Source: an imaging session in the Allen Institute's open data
# One picture out of eight lifts the inhibitory network of a mouse that ignores its task

This mouse was supposed to lick whenever a flashing picture changed. It did so on 2 of 352 chances. The session is therefore close to an hour of unrewarded viewing, and it shows what the inhibitory neurons of primary visual cortex do when the pictures are not guiding behaviour.

The flashes themselves made only a small ripple in these cells. The level on which that ripple rode moved much more. One of the eight pictures lifted the population's fluorescence from about 16% to 25% above baseline for as long as it kept repeating. A half-second fidget of the body briefly did about as much. Meanwhile the response to a missing flash, often read as a sign of expectation, more than doubled over the hour in an animal that was walking more and more but earning almost nothing.

## The circuit and the experiment

Other work divides cortical inhibitory neurons into a few families. Parvalbumin (PV) cells inhibit the cell bodies of excitatory neurons, and somatostatin (SST) cells inhibit their dendrites. VIP cells mainly inhibit SST cells, which inhibit them in return. Layer 1 holds further types, including neurogliaform cells, which act slowly on the tips of dendrites. Because these families inhibit one another, a stimulus can raise some and lower others.

Here all the families were targeted with the same calcium indicator, jGCaMP8s, in a 20-week-old male mouse. None can be told apart by its label, so every assignment of a cell type below is a guess. The recording covers 364 cell bodies in a column 400 µm wide, at eight depths from 36 to 298 µm, sampled about 11 times a second. That spans layer 1 to roughly the bottom of layer 2/3. Activity is given as the percentage rise of fluorescence over baseline (ΔF/F), and differences in it as points.

Eight natural pictures, the usual training set for this task and so presumably familiar, were flashed for 250 ms every 750 ms. One picture repeated for typically 9 seconds before another replaced it. There were 357 such changes, and 169 flashes were left out at random. Five minutes of grey screen came before and after, and ten repeats of a 30-second film ended the session. The mouse licked 25 times in all. Its seven rewards, five of them given free, came in the first seven minutes of the pictures. It walked slowly, at about 5 cm/s, for 36% of the hour.

The standard visual responses were intact. Signals began to rise about 50 ms after a flash, and 63% of cells rose with repeated flashes. These cells were broadly tuned, typically giving at least half their best response to four of the eight pictures. A new picture evoked 2.5 times the response of the preceding repeat (4.2 against 1.7 points). On held-out trials, the rise evoked by a single flash identified the picture 66% of the time (chance 12.5%) and told a change from a repeat 78% of the time (chance 50%). The cells' levels during a repeated flash identified the picture 97% of the time. The cortex thus held the information that the mouse did not act on.

## One picture sets a different level

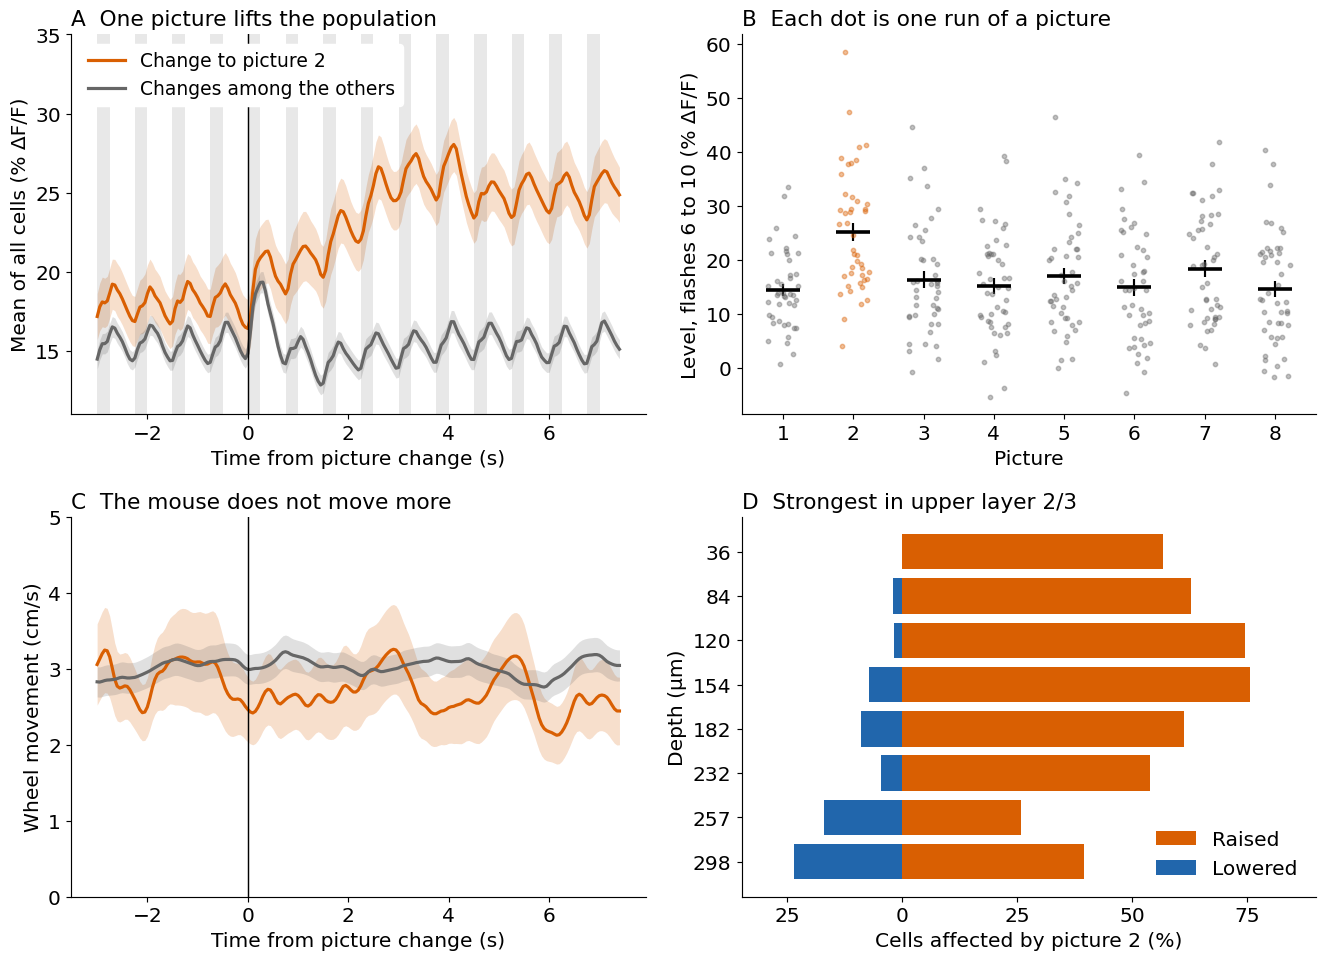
**1. A single picture raises most of the network and holds it there.** In the figures, narrow grey bars mark flashes and coloured bands show standard errors. During the sixth to tenth flashes of the picture here called picture 2, the population averaged 25% ΔF/F. For the other seven it averaged 14 to 18%. None of 5,000 shuffles of the picture labels gave so large a gap. Picture 2 raised 210 cells (58%) and lowered 27. No other picture raised more than 46, although pictures 1 and 8 each lowered more than 100. Separate halves of picture 2's 44 runs agreed closely on which cells were affected (correlation 0.95).

The flash-locked response gave little hint of this. The first flash of picture 2 evoked an ordinary 3.7 points, within a range of 2.7 to 6.4 across pictures. What changed was the floor between flashes, which stood at 24% instead of 15%. It climbed over about three seconds and sank about as fast when another picture took over. Part of that slowness is probably calcium accumulating, since estimated firing was already raised in the first cycle. The cells seem to receive a drive that persists through the repeats.

The mouse did not move more during this picture. The lift was about the same with the wheel nearly still (21% against 10%) as with it moving (30% against 20%), and 8.9 points of it remained after allowing for movement, time and prior activity. Cell bodies gained four times as much light as the surrounding mesh of fibres, so the signal was their own. It was also layered: 68% of cells down to 154 µm were raised, against 33% in the two deepest planes.

One explanation is that picture 2 puts a weak or small feature over this patch of the visual field. VIP cells are known to prefer low contrast and SST cells high contrast (Millman and colleagues, 2020), so such a picture could tip their mutual inhibition and free the upper layers. VIP and PV cells also build up their responses over seconds of stimulation (Heintz and colleagues, 2022). Alternatively, the picture may have aroused the mouse without making it move. The cells it raised were not especially those raised by walking (rank correlation −0.11), which weighs against ordinary locomotor arousal. But neither the pupil nor the pictures could be examined, so the cause remains a guess.

## What a missing flash uncovers

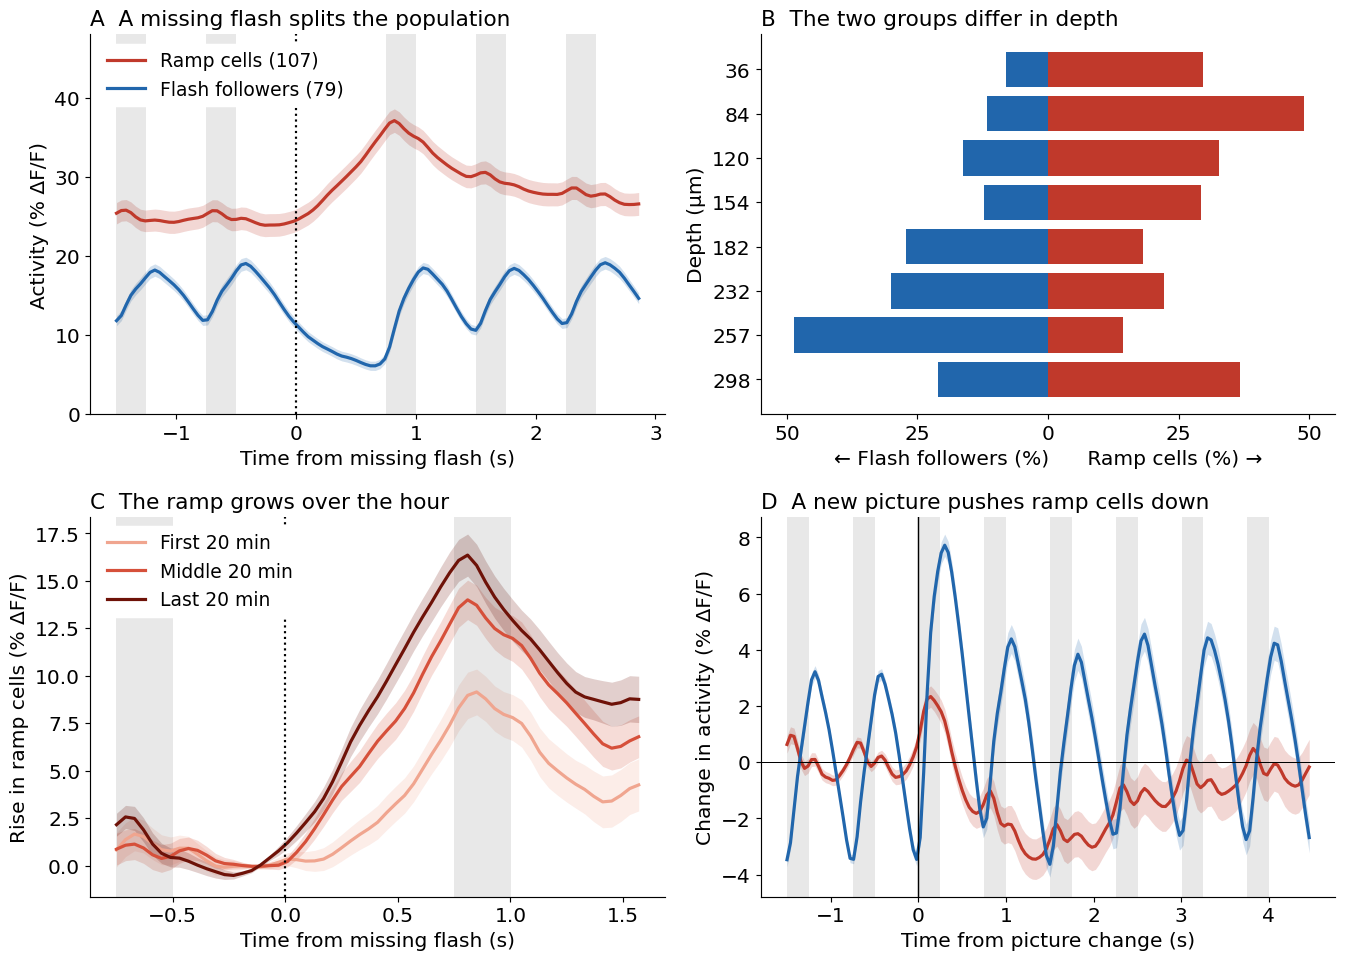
**2. Three cells in ten ramp up when a flash fails to come.** In 107 cells (29%), activity climbed smoothly through the gap, gaining 9.6 points on average and 52 in the strongest cell, until the next flash cut it off. These ramp cells rose as a group on 88% of omissions. Of cells picked using half the omissions, 98% also rose in the other half. The ramp appeared in the still mouse (about 6 points) and was about twice as large during walking (11.4). Cell bodies gained ten times as much light as the surrounding fibres.

Another 79 cells (22%), the flash followers, sank when their flash was withheld, so the population as a whole rose by only about 1 point. The two groups tended to lie at different depths. Ramp cells made up 49% of cells at 84 µm and 14% at 257 µm, while followers went from 12% to 49%. The deepest plane broke the trend, with 37% ramp cells.

Such ramps are known from VIP cells in mice performing this task with familiar pictures (Garrett and colleagues, 2020). Here they needed neither performance nor ongoing reward, and they looked more like release from inhibition than surprise. In the still mouse, ramp cells sat near 10% ΔF/F during the last ten minutes of flashes and reached about 18% towards the end of the few late omissions that found it at rest. They then averaged 29% during the grey screen that followed. An omission only carried them part of the way to where they settled with no pictures at all. At rest they were also higher on the opening grey screen than during the early flashes (18% against 14%), although slow baseline drift makes the size of that gap uncertain. Electrode recordings likewise find that visual cortical firing ramps straight through the moment of an omitted image, even during passive viewing (Nitzan and Buzsáki, 2025).

Picture changes point the same way. A new picture drove the followers hard, and after a brief rise the ramp cells fell 2.5 points below their earlier level, recovering within about four seconds. Across cells, the bigger the omission ramp, the deeper this dip (rank correlation −0.51). A general surprise signal should rise for both events. A cell inhibited by visually driven neighbours should behave as these did.

**3. The ramp grows over an hour with almost no reward.** It averaged 5.4 points in the first 20 minutes, 10.6 in the second and 13.1 in the last. It grew in 89% of ramp cells. The recording was not simply becoming more sensitive. Responses of flash-driven cells shrank from 3.3 to 2.5 points over the same period, and the ramp cells' response to fidgets stayed at 11 to 13 points.

Behaviour did change, as walking rose from 18% to 59% of the time. Yet omissions that found the mouse still showed similar growth, from 3.4 to 7.5 to 11.0 points. Allowing for movement, picture and starting level together left about half the increase, 4 to 5 points per hour. That remainder was statistically borderline (p = 0.02 to 0.08, depending on how movement is measured), so state may explain much of the growth.

A possible mechanism for the rest is that repetition gradually strengthens the inhibition each flash imposes, leaving more to release. SST cells do become more active as a stimulus grows familiar over days (Hayden and colleagues, 2021). However, the followers' own flash responses weakened here, from 4.6 to 3.7 points. If inhibition grew, it did so at their synapses or came from other cells. A slow rise in the ramp cells' excitatory drive would fit too.

## What movement and a film do

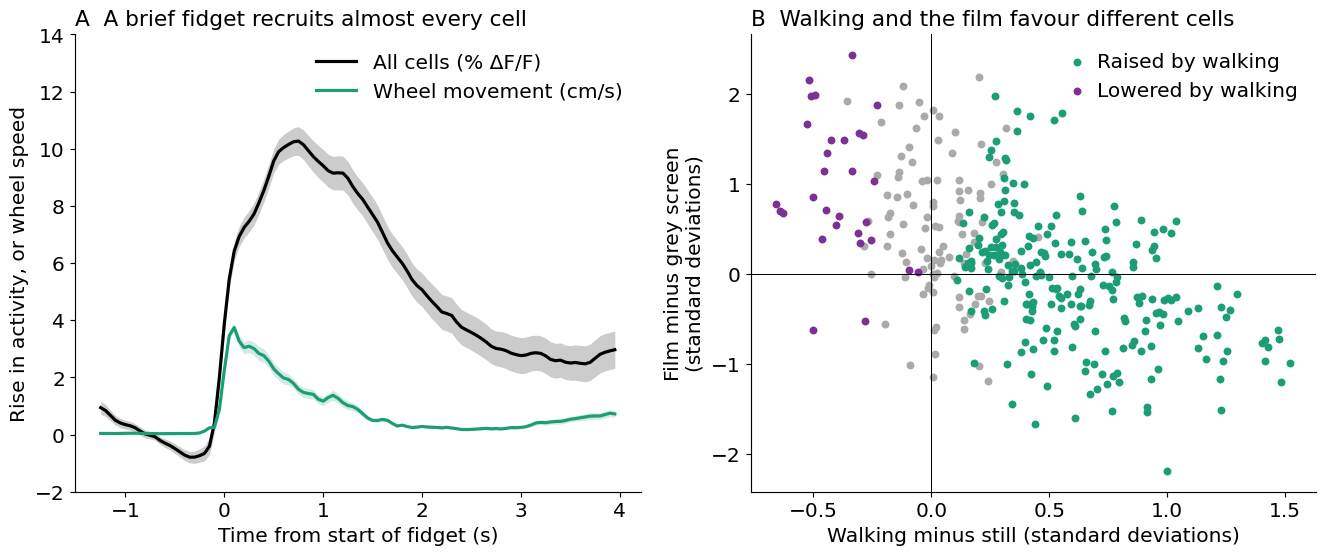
**4. A fidget recruits nine cells in ten.** On 179 occasions the resting mouse jerked the wheel for about half a second, moving it some 2 cm, and stopped again. Activity rose in 326 cells (90%) and fell in 10. The average rise was 9.4 points. That matches the difference between sustained walking and rest (9.0 points) and is about twice the response to a new picture. The rise scaled with the movement, from about 5 points for jerks under 1 cm to 11 for those over 2 cm. It was largest at 232 and 257 µm, about 12 points against 7 in the upper four planes. Fidgets in front of the grey screen were smaller movements and gave a correspondingly smaller rise (5.8 points).

The response peaked 0.75 seconds after the movement began and stayed above half its height until nearly 2 seconds, after the wheel had settled. A shift of the brain under the microscope could contribute to the first sharp step, and the surrounding fibres did gain about half as much light as the cell bodies. But displacement should brighten some cells and dim others, and should end with the movement. A brief pulse of arousal, perhaps carried by acetylcholine or noradrenaline, is the likelier cause. For these neurons, a mouse that is not running is far from being in one steady state.

**5. A film strongly excites the few cells that walking lowers.** Sustained walking was more selective than a fidget. It raised 231 cells (63%), including 89% of those at 232 µm, and lowered 30 (8%), of which 11 lay in the deepest plane. The film, which the mouse watched without walking, evoked repeatable patterns in 91% of cells but shifted their average levels in different directions.

A cell's response to walking during the pictures predicted that shift (rank correlation −0.56, and negative at all eight depths). Of the 30 cells lowered by walking, 28 were more active during the film than at rest during the preceding grey screen; the group rose by 25 points. Of the 73 cells most strongly raised by walking, 59 were less active, and that group fell by 13 points.

Only the rise can be credited to the film with any confidence. The film came once, at the end, during a long rest, and long rests during the pictures shifted cells along the same axis when compared with brief ones (about −0.6). Rest alone lowered the walking-raised group by about 7 points, half its fall, and that group actually rose in the film's first ten seconds. The relation also largely vanished under one treatment of drift when the opening grey screen served as the reference. By contrast, long rest added only about 6 points to the walking-lowered cells, whereas the film's first ten seconds added about 45.

Molecularly identified interneurons show a related division. Putative PV basket cells are most active at rest and are excited by visual stimuli, whereas cells of the Sncg family are active during running and suppressed by them (Bugeon and colleagues, 2022). The walking-lowered cells resemble the first kind, and may supply inhibition that follows the scene while the animal rests.

## Rare bursts and shared tides

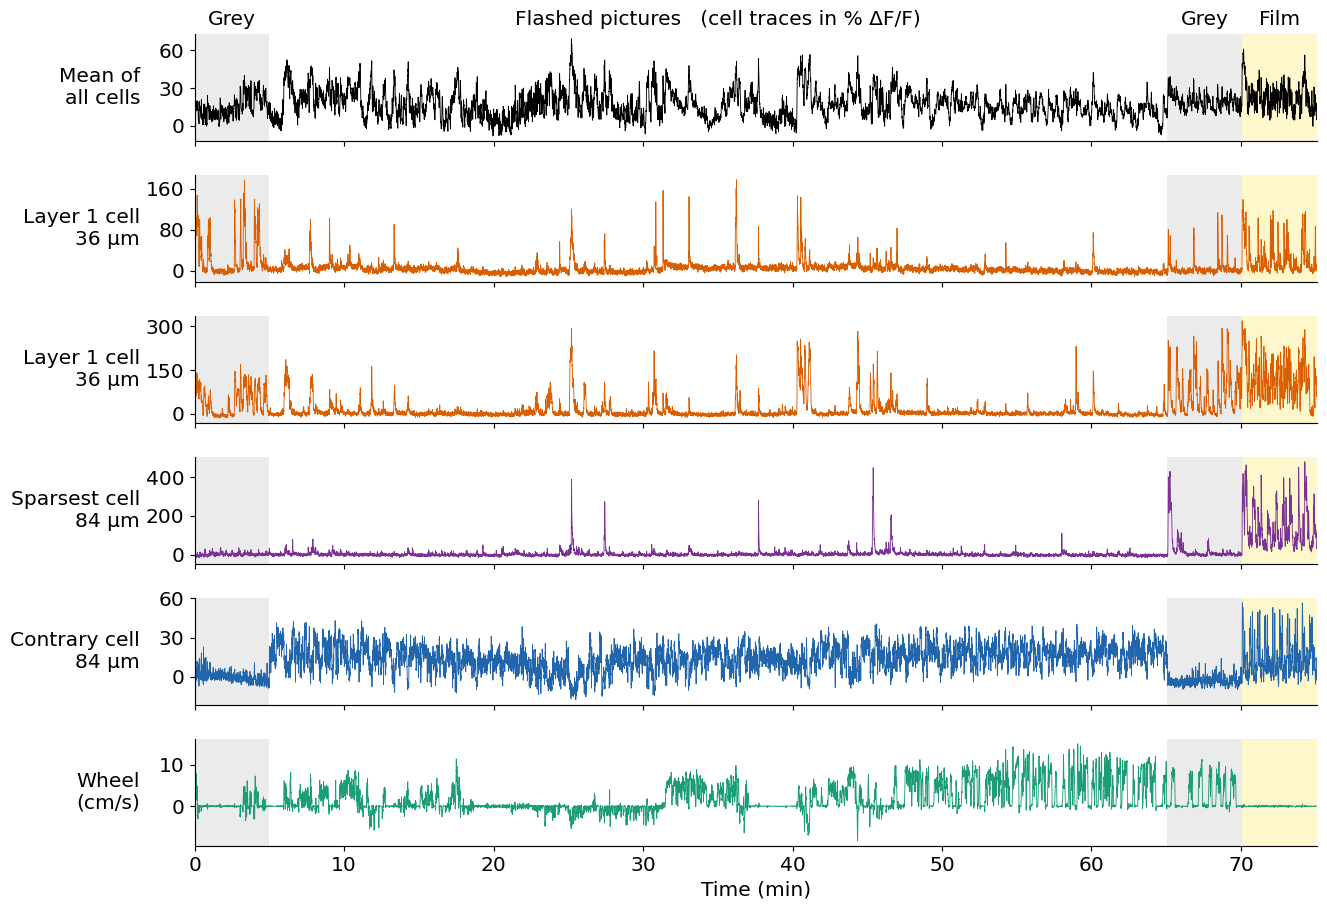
**6. The flashing pictures leave part of layer 1 nearly silent.** Most of these inhibitory cells fluctuated continuously. But 11 of the 37 cells at 36 µm had flat traces broken by large, isolated bursts, against 2 of the 327 deeper cells. The contrast held among the cells with the cleanest signals. A typical burst reached 88% ΔF/F and lasted about two seconds.

These 11 cells burst 0.4 times a minute during the flashes, twice a minute on the grey screen and four times a minute during the film. Across all 37 layer 1 cells, 30 had more large events on grey than during flashes. The rare bursts were not independent accidents. In the typical cell, 76% came when the deeper population was in the top tenth of its range. These cells behave as though they had a high threshold that only the largest network surges cross.

The sparsest cell of all, at 84 µm, gave five large bursts in the hour, reaching 450% ΔF/F, and four of them came during picture 2. In the film it burst four times a minute.

Another cell at that depth did the opposite of nearly everything around it. It was quiet on grey, switched on with the flashes and stayed on for the hour. It dipped at omissions, during picture 2 and whenever the population surged. Its correlation with the population was −0.32, where the median cell's was +0.54, and this held without any correction for background light. A second cell at 120 µm behaved alike, and only 11 cells had a negative correlation at all.

In auditory cortex, Martinotti cells, a type of SST cell, are known to control the sensory responses of layer 1 interneurons tightly (Abs and colleagues, 2018). The two contrary cells have the profile expected of neurons that hold down both the ramp cells and layer 1 while pictures flash. That is a guess from their timing, as no connection was measured.

**7. Shared activity barely fades sideways but is weak in the deepest cells.** With the average response to each stimulus set aside, one common fluctuation carried 32% of the remaining variance, and 97% of cells followed it in the same direction. It tracked wheel movement only loosely (correlation 0.35). Two cells at the same depth correlated at 0.35 when less than 50 µm apart, and still at 0.31 when more than 300 µm apart. Picture preferences were likewise only slightly more alike in close neighbours.

The depth at which a pair lay mattered much more. Pairs at 84 µm correlated at 0.45, but pairs within either of the two deepest planes at only 0.16 to 0.17. The decline was uneven, with 0.24 at 182 µm and 0.38 at 232 µm, where walking drove the most cells. The cleanest cells showed the same drop in the deepest planes, so dimmer signals do not explain it. The upper inhibitory network thus shares much of its activity across this whole 400 µm field. Widely spreading modulatory and feedback axons, perhaps helped by electrical coupling among interneurons, could produce that, while the deepest cells may depend more on their own visual inputs.

## What this adds up to

In this one mouse, the inhibitory cells shared a slowly varying level that movement and one particular picture could each raise by about nine points. The picture acted most on the upper planes, whereas movement also acted strongly at 232 µm. Cells near 250 µm followed the individual flashes most faithfully. A gap in the flashes mainly redistributed activity, raising three cells in ten and lowering two.

The simplest reading is that some visually driven inhibitory cells hold down the ramp cells, and that much of what looks like a response to absence is that group escaping. This cannot be a simple seesaw between followers and ramp cells. Over seconds the two groups rose and fell together (correlation 0.77), and picture 2 raised half of the followers too.

Excitatory cells were not recorded, so a rise in these neurons could mean either more inhibition of the cortex's output or, through VIP cells, less. Nor is there an engaged stretch of behaviour to compare with. The session does show that omission ramps can be large, and can grow, in an animal that is not doing the task.

